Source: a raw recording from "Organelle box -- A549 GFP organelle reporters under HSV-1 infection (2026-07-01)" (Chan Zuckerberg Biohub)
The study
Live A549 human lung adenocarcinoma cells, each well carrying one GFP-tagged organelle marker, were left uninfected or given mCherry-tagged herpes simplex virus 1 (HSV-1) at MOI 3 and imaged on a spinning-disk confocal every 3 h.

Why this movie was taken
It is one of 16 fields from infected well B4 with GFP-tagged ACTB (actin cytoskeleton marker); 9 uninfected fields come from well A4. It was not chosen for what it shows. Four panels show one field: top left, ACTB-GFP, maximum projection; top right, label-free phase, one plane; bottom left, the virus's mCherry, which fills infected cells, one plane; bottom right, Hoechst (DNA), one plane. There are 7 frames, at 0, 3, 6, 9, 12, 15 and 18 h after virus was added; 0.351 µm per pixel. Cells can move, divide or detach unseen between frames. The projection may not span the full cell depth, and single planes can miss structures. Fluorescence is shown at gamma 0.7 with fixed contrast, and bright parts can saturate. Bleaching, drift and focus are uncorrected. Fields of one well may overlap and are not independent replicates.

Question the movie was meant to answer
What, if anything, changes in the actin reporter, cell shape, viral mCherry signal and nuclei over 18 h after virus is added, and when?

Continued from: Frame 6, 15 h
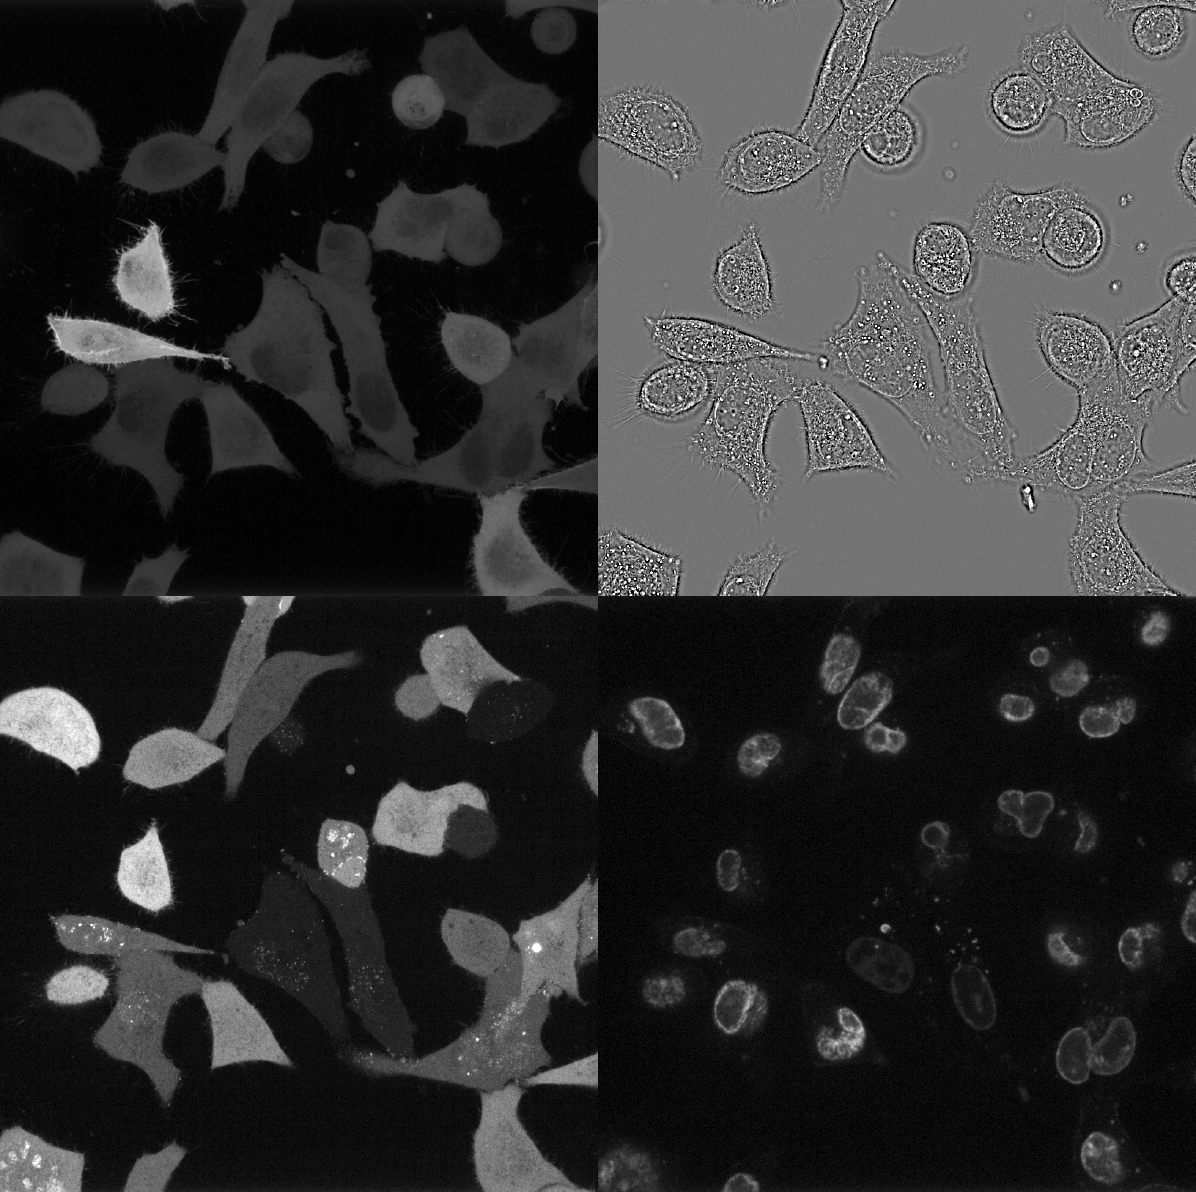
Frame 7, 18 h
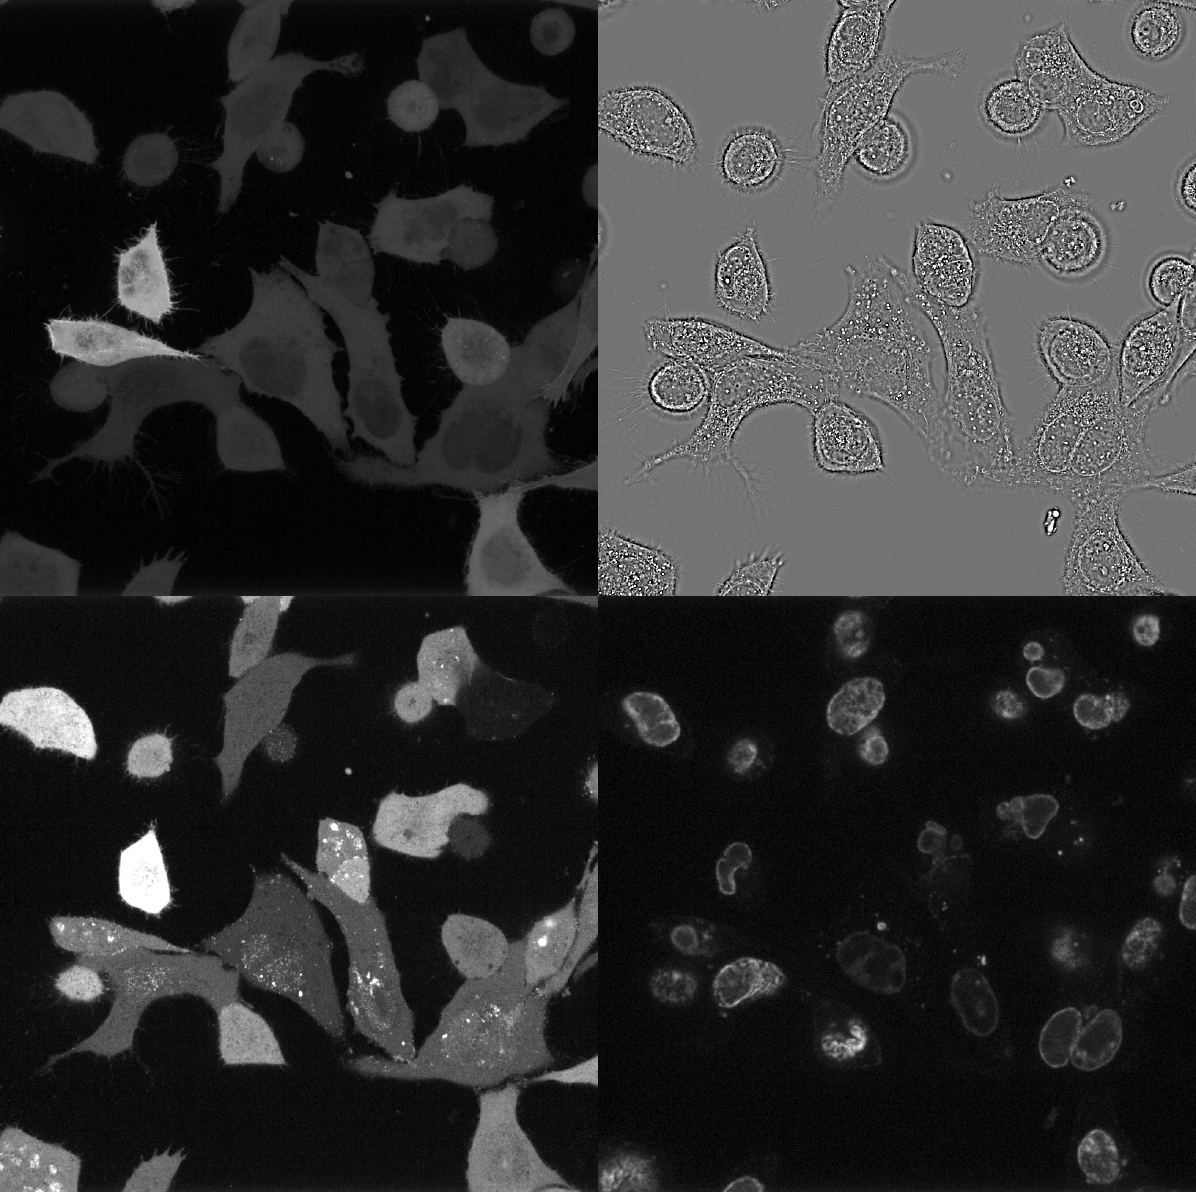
The late central neighbours now enter a stronger phase of viral expression: mCherry rises about threefold in both over 3 h, their perinuclear puncta enlarge and brighten, and dark areas widen in the broader cell's Hoechst-stained nucleus. This strengthens the case for delayed infection, with replication compartments probably displacing chromatin. Both remain spread, so rising expression does not itself force rounding.

Elsewhere adhesion still fails cell by cell. A lemon-shaped cell, round at 9 h and re-spread by 12 h, balls up again into a sphere with radiating fibres, while the oval below the tailed strong expresser stays oval. The cell beside that oval withdraws into an arch, leaving branched fibres at its former footprint. Its angular neighbour also shortens and thickens. The teardrop strong expresser keeps its outline as mCherry reaches saturation and its nuclear rim bends.

Most infected cells retain cytoplasmic mCherry, arguing against widespread lysis by 18 h. One peripheral cell stays round with almost no mCherry, so shape and reporter remain poorly coupled cell by cell. At the population level the contrast is plain: uninfected cells have spread and divided to cover about 90–100% of their fields, while these cover about 36%, so most of the lost adhesion goes with infection.

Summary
A549 shape reflects a balance between actin-driven spreading, contraction and adhesion, and HSV-1 expression rises while that balance shifts. At 0 h the cells form spread islands with interphase nuclei and no mCherry. By 3 h some retract, and by 6 h many are round or spindle-shaped, with retraction fibres or blebs around ACTB-rich rims; their footprint falls from 68% of the field at 0 h to 38% at 6 h and 34% at 9 h. mCherry first appears at 6 h, spreads across most cells by 9 h and generally intensifies through 18 h. From 9 h, many nuclei show Hoechst-stained rims around dark lobes, probably host chromatin displaced by replication compartments, as known for HSV-1 (PMC5378911).

Retraction is partly reversible: several rounded cells re-spread by 12 h while accumulating mCherry, and blebs form, disappear and return. The broad central neighbours lag. One shows nuclear change by 12 h, both show weak mCherry by 15 h, and both brighten about threefold by 18 h while still spread. Other cells contract again by 18 h, but most retain cytoplasmic mCherry, arguing against widespread lysis.

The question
Shape changes at 3–6 h, before most cells show reporter. mCherry begins at 6 h, is widespread at 9 h and bright at 15–18 h. Nuclear reorganization is suggestive at 6 h and clear from 9 h. The uninfected well settles much of the cause: in three of its fields cells keep spreading (65–75% to 90–100% coverage), enter mitosis and stay free of mCherry and nuclear rims, while two other infected fields collapse on the same schedule as this one. Early retraction therefore goes with infection, although one well per condition cannot exclude a well or inoculum effect. No mitotic figures appear in this field. ACTB moves among spread margins, fibres, bleb rims and diffuse signal. Its typical brightness within cells falls about 40% over 18 h, against 12–15% in uninfected fields, so bleaching explains only part; host shutoff is plausible but untested. Shape tracks mCherry poorly from cell to cell, as round dim cells and spread bright cells coexist at 18 h.

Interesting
1. Two adjacent cells beside the narrow central neighbour, separate at 0 and 6 h, seem to share one mCherry-filled body at 9 h with no ACTB border inside it, and their nuclei lie side by side by 15–18 h. This could be virus-driven cell fusion. Confidence is low to moderate, since overlap could look similar. Test with z-stacks, a membrane marker, mixing of differently labelled cells and fusion-defective virus.

2. The late central pair began with unusually dim Hoechst nuclei, perinuclear Hoechst puncta and, in one cell, large vesicles. Uninfected fields contain similar dim nuclei, so the trait is pre-existing variation. Dye efflux or altered endolysosomes might mark cells slow to become infected, but cell-cycle position, motility and local density are known to bias HSV-1 gene expression (PMC5676043) and compete as explanations. The association rests on two cells; the link is a guess. Test by sorting on Hoechst brightness and cell-cycle stage, inhibiting ABCG2 and timing viral genome entry.

3. At 18 h, coarse mCherry puncta fill several moderately bright cells, while some of the brightest look smooth. Lysosomal turnover or aggregation may differ between cells. Confidence is moderate for the pattern, because saturation may hide puncta, and low for the cause. Test with LAMP1, LC3 and lysosomal inhibitors at lower exposure.

